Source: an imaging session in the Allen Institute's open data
# A glance changes which cells answer: deep excitatory neurons in the visual cortex of a restless mouse

A mouse with its head held still sees the same photograph flashed again and again. One neuron in its visual cortex answers five flashes in a row while another stays silent. Then the eye jumps by about nine degrees. The first cell nearly stops, and the second takes over. The photograph has not changed.

This mouse had no task that day, but it kept shifting its gaze and breaking into sprints. The two habits acted differently on the deep layers of its primary visual cortex. Gaze helped decide which cells answered a picture, and running, with the arousal that accompanies it, scaled how strongly they answered. Each explained about six times more of the flash-to-flash variation in a response than did repetition of the picture. Among these cells lay a smaller group that was active between the pictures and when the animal moved.

## The cells and the experiment

The recording follows 104 excitatory neurons 375 micrometres below the surface of primary visual cortex, in a four-month-old male. That depth corresponds roughly to upper layer 5, near its border with layer 4. Layer 5 is known to combine input from the thalamus and the upper layers, and to send the result to other cortical areas and to structures that guide movement. The targets of these particular cells are unknown.

The cells made the calcium indicator GCaMP6f, which brightens when a neuron fires. Responses below are percentage increases in that brightness. The glow of the surrounding mesh of axons and dendrites, the neuropil, has been subtracted.

The mouse had been trained to report changes of picture, using a different set of photographs, but in this session the reward spout was withdrawn and it simply watched. According to the session record, it had met these eight photographs on only one earlier day. For an hour a picture appeared for a quarter of a second, every three quarters of a second, with grey in between. The picture changed 357 times, and 192 scheduled flashes were left out. Five minutes of grey came before and after, followed by ten showings of a 30-second film.

The mouse ran during 48% of flashes, at a median of 35 centimetres per second. It made about 500 saccades, or rapid eye movements, during the hour, with a median horizontal size of about 6 degrees. Angles are approximate because they assume a standard mouse eye.

Forty-six cells reliably brightened by more than 5% to at least one photograph. I call them picture cells. Most began to respond within a tenth of a second, and they were highly selective: in 31 of them, no second picture drew even half the best response. The population's response to a single flash identified the picture 91% of the time on held-out trials, against one in eight by chance.

## 1. Gaze selects among cells that prefer the same picture

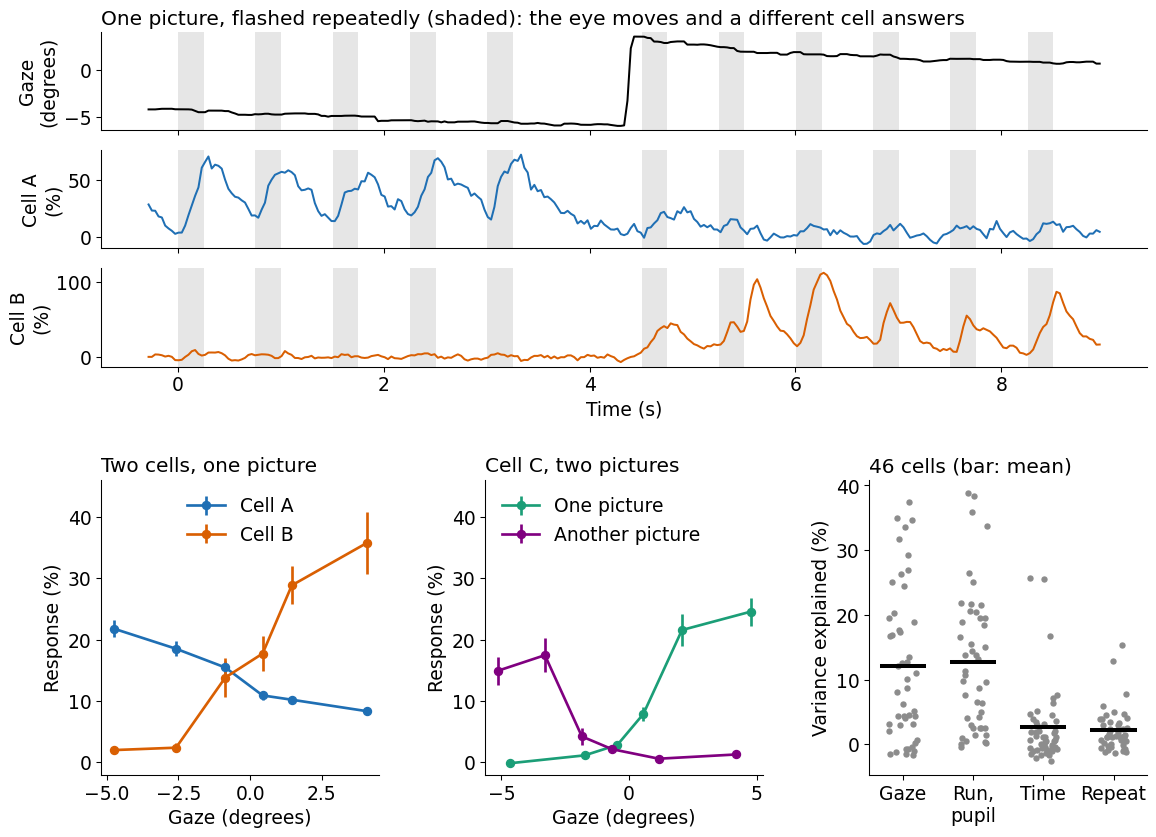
The traces at the top show the clearest handover between two cells, while the mouse was running. One flash happens to be omitted just before the eye moves. The curves below show that the same two cells kept their opposite gaze preferences across the hour.

Such dependence was the rule. Horizontal eye position helped predict the response in 37 of the 46 picture cells, beyond what running, pupil size, elapsed time and repetition could predict. Between the leftmost and rightmost quarters of eye positions, about 8 degrees apart, the median cell's response changed 2.3-fold. Of 26 cells that changed more than twofold, 18 favoured one side and 8 the other.

On held-out trials, gaze alone accounted for an average of 12% of the flash-to-flash variance in a cell's response to its best picture, and up to 38%. Running and pupil together accounted for 13%, elapsed time for 3% and repetition for 2%. All of these combined explained 32%, so most of the variability remains unexplained.

The switch was immediate and did not need running. In the stationary mouse, a saccade towards a gaze-sensitive cell's favoured side raised its response from 0.3 to 1.5 times its average by the next flash. A saccade away lowered it from 0.8 to 0.4. Allowing for movement of the brain under the microscope barely changed the share explained by gaze, from 12% to 11%.

The probable mechanism is simple. Each cell views a small patch of the retina, and a saccade slides a different part of the photograph over that patch. The alternative, an eye-position signal that turns a cell up or down whatever it sees, fits less well. Eight cells depended clearly on gaze for two pictures, and four of them favoured opposite sides for the two, as cell C does in the figure. Also, none of the six cells that preferred one of three particular photographs showed a gaze effect, against 37 of the other 40. My guess is that those three photographs vary little along the horizontal in the region these cells view. Receptive fields were not mapped, so this is untested.

Gaze also created correlations that could be mistaken for connections. Among cells preferring the same picture, pairs favouring the same side fluctuated together, with a mean correlation of 0.28 after allowing for running and pupil. Pairs favouring opposite sides fluctuated in opposition, at −0.16. Allowing for gaze reduced these values to 0.15 and 0.01.

A glance replaced only part of the active set. During running, 51% of the cells that answered one flash strongly did so again after a shift of more than 5 degrees, against 69% when the eye stayed still. The picture's identity therefore survived, at some cost. A readout trained with the eye on one side named the picture correctly about 87% of the time on that side, and 73 to 80% on the other.

## 2. Running nearly doubles the response and preserves the preference

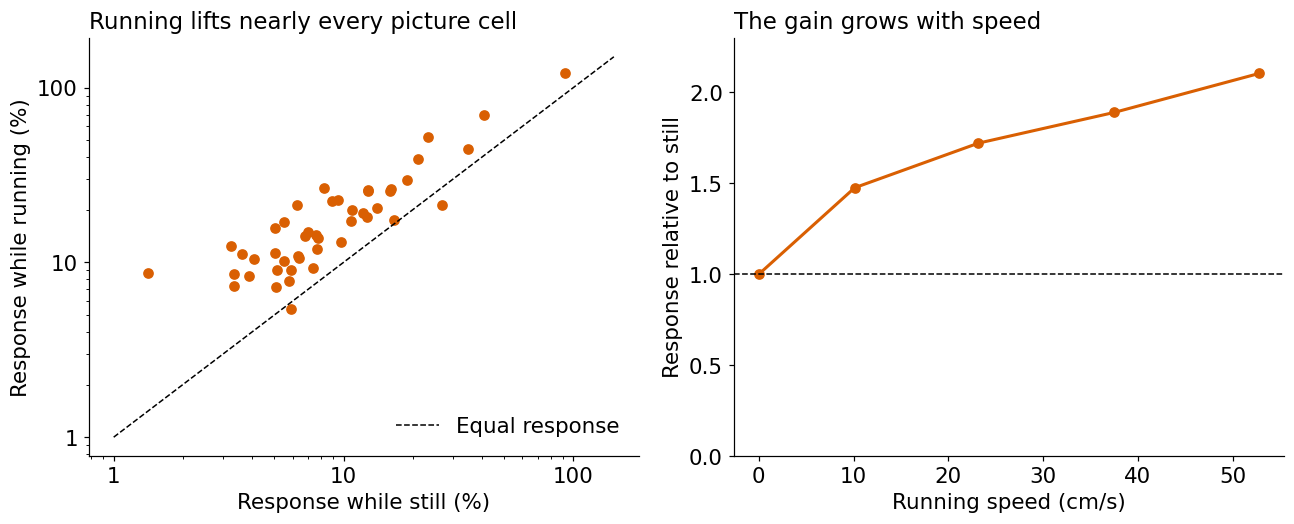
Whereas gaze pushed cells in opposite directions, running pushed almost all of them up. Responses to the best picture were 1.85 times larger during running than at rest (95% interval 1.74 to 1.95). Forty-four of 46 cells increased, 37 of them significantly, and just one was significantly suppressed. The middle half of the cells gained between 1.5-fold and 2.3-fold. The gain grew with speed, from about 1.5 at a walk to 2.1 above 45 centimetres per second.

Running acted much like a multiplier. Forty-two cells kept the same best picture, and on a grey screen running added only about 0.2 percentage points to the typical picture cell's brightness. The larger responses carried more information: a single flash identified the picture 97% of the time during running and 86% at rest.

Eye position does not explain this gain, which stayed at 1.85 when gaze was near the centre. Arousal explains some of it. In the resting mouse, responses were 1.3 times larger with a wide pupil than with a narrow one. Yet at similar pupil sizes running still gave a factor of 1.6. The gain arrived within the first second of a run, before the pupil had fully widened, and most of it vanished within a second of stopping. A smaller remainder faded over tens of seconds as the pupil narrowed.

This suggests a fast signal tied to movement on top of a slower one tied to arousal. Better visual coding during running is well established (Christensen and Pillow, 2022, Nature Communications). A common explanation is that interneurons containing the peptide VIP release excitatory cells from inhibition, although recordings of the interneurons show that this account is incomplete (Pakan and colleagues, 2016, eLife). This session cannot identify the pathway.

## 3. One cell in ten is active between the pictures

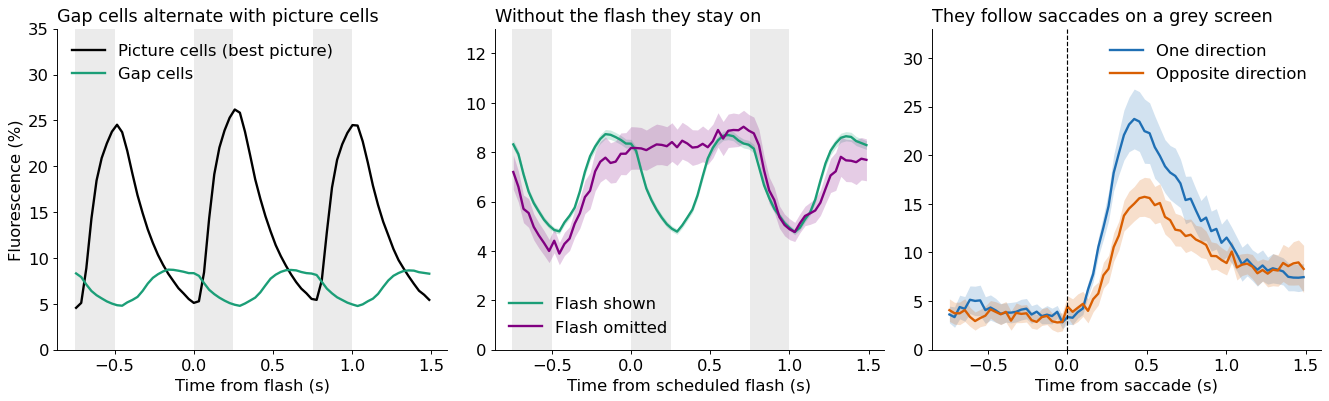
Eleven cells brightened during the grey interval after at least one picture. I call them gap cells; only one was also a picture cell. As a group they dimmed when a picture appeared, reached their lowest point about 0.3 seconds later, and recovered by 0.6 seconds. Three very active cells supplied most of this rhythm. The patch of cortex therefore alternated between two sets of active neurons in each flash cycle.

When a flash was omitted, the dip was missing. Gap cells stood at 8.3% above baseline, compared with 4.3% at the same moment of the preceding flash. That difference could be read as a signal that an expected picture had failed to arrive. The time course argues for something plainer, because the group mostly stayed at the level it reached in any grey interval. Only three cells, all gap cells, rose clearly during the omission.

A likely cause of the dip is inhibition recruited by the picture. The group is not uniform, however. Some members gave a burst after the picture ended, which looks like a response to its disappearance, and their dip may be just the fading of that burst. Others kept climbing when the grey interval was prolonged. In upper layers, activity that ramps between flashes is typical of VIP interneurons viewing familiar pictures and is rare in excitatory cells (Garrett and colleagues, 2020, eLife). Here a few deep excitatory cells did something similar with pictures that were still fairly new.

## 4. About half of the gap cells respond to eye movements

During the long grey periods, with no picture to slide across the retina, 13 cells responded clearly to saccades. Six were among the 11 gap cells, and only seven among the other 93 cells (p = 0.0004). Part of this overlap may reflect general excitability: gap cells were among the most active on a grey screen, and a quarter or more of similarly active cells also responded.

The response favoured one direction. Twelve cells responded to saccades one way and three to saccades the other way, with two responding to both, although the movements were of similar size. Gap cells brightened by an average of 11% for the favoured direction and 4 to 6% for the other, while picture cells changed by about 1% at most. The rise began about a tenth of a second after the eye moved. The same bias held during the hour of pictures, when 22 cells responded to the favoured direction and three to the other.

The group average, shown in the right-hand panel above, hides a division. Two cells supplied more than two-thirds of it, brightening by roughly 40% and 70% after saccades in the favoured direction. The three cells that rose during omissions did not respond to these saccades at all.

Saccades often accompanied the start of a run: 79% of starts had one within a second, against 30% of random moments. But gap cells still brightened by 9% after saccades in the favoured direction when the mouse stayed put. They also brightened by 8% at the start of runs with no detected saccade, led by the same two cells, so these are not purely eye-movement cells. All eleven were more active during running, by a median factor of three to four.

Other work has shown that the pulvinar, a nucleus of the thalamus, sends mouse visual cortex a direction-specific saccade signal. It persists when the retina is silenced and weighs more heavily in deeper layers (Miura and Scanziani, 2022, Nature). The responding cells are plausible recipients. That remains a guess, since the screen's edges still moved across the retina, and a saccade may come with an attempted head movement.

## 5. The strongest responses barely adapt

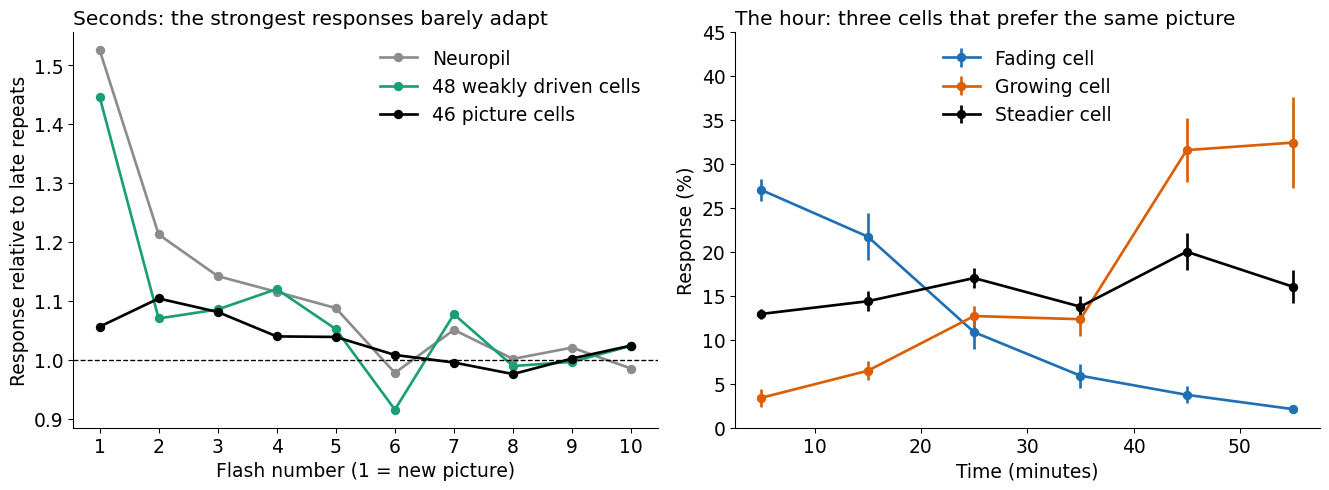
Repetition usually weakens cortical responses, and in the neuropil it did. The first flash of a new picture drew 1.53 times the response to late repeats, meaning the fifth flash onwards. The second drew about 1.2 times, and the excess was gone by the sixth, some four seconds after the change. The 48 cells that were neither picture cells nor gap cells showed a similar first-flash advantage of 1.45. Their signals were tiny and may include leftover neuropil.

Picture cells viewing their best picture behaved differently. Their first response was only 1.06 times their late response (interval 0.99 to 1.13), once the lingering glow of the previous flash is allowed for. Without that allowance the ratio is 1.17. Choosing cells by their first-flash responses, and testing them on other trials, gave 1.04 to 1.09. The result is therefore not just a matter of having picked cells that resist adaptation.

The average conceals differences. Thirteen cells adapted significantly, by up to about half. Four did the reverse, and their late responses were two to nearly three times their first. State mattered too: the first-flash advantage was 1.16 at rest and 1.02 during running.

Other recent history left little detectable trace. The identity of the preceding picture reliably altered the response to a change in only one of the 46 cells, though each pairing occurred only about six times. The extra pause given by an omitted flash raised the next response by 7%, which was indistinguishable from no effect.

One interpretation is that a new picture briefly excites many weakly matched cells, after which activity narrows to the well-matched ones. Synapses that tire with use could produce the broad decline, while local excitation or weakening inhibition could sustain the strong responses. The pictures' relative novelty may also contribute, but one session cannot test that.

## 6. A steady population hides cells that fade and grow

Across the hour, the average picture response changed little. In the last twenty minutes it was 0.92 times its size in the first twenty, even though the share of time spent running fell from 65% to 32%. At comparable speed and gaze the ratio was 1.04.

Individual cells changed far more. Five more than doubled their response and eight lost more than half. Behaviour is known to contribute to such drift (Sadeh and Clopath, 2022, eLife), but after allowing for speed, gaze and pupil, 14 cells still grew significantly and eight declined.

The right-hand panel above shows two of the largest changes beside a steadier cell; all three preferred the same photograph. Between the first and last twenty minutes, one fell from 24% to 3% while another rose from 5% to 34%. Fatigue of a shared input cannot explain both. This fading cell had not died or left the focal plane, because it answered the film at the end of the session with a 35% response. Across cells, changes in resting brightness were only weakly related to changes in response (rank correlation 0.24, not significant). A slow shift of focus may still account for some cases: the tissue slid sideways by about a cell's width over the hour, and the cell that faded most barely answered the film.

A readout trained on the first twenty minutes remained about 85% correct in the last twenty, compared with 89% for one trained on that late period. My guess is that cells were still redistributing their responses to pictures first met in the previous exposure. Slow changes in excitability, unrelated to learning, could look the same.

## 7. The quiet cells respond to other things

The 48 cells that did little for the photographs were mostly capable of vigorous visual responses. Thirty-four of them responded reliably to particular moments of the film. Their median peak was 28%, measured on held-out showings, against a peak of 3% for their best photograph, or 4% during running.

In all, the film drove 74 of the 104 cells. The size of a cell's best photograph response said almost nothing about its film response (rank correlation 0.06). The most strongly driven picture cell doubled its brightness for each of two photographs, yet managed less than 20% for the film.

The film offers motion and many more patterns than eight still pictures, and either could explain the difference. The pupil was also wider by then, but running and arousal gave only about a twofold gain during the photographs. Near-silence during the photographs thus probably reflects selectivity. This fits the gaze result: if a shift of several degrees can switch a cell on or off, eight photographs will often miss what it needs.

## What this patch of cortex passes on

In this one mouse, deep excitatory cells gave a sparse and sustained report of each picture. A large glance replaced part of the active set, and running amplified it. A second, smaller and more mixed set was active between the pictures and during running, and about half of its members also responded to eye movements. A circuit receiving both could learn about the scene and about the movements that had just changed the view. Whether the two sets project to different targets is a question this recording leaves open.

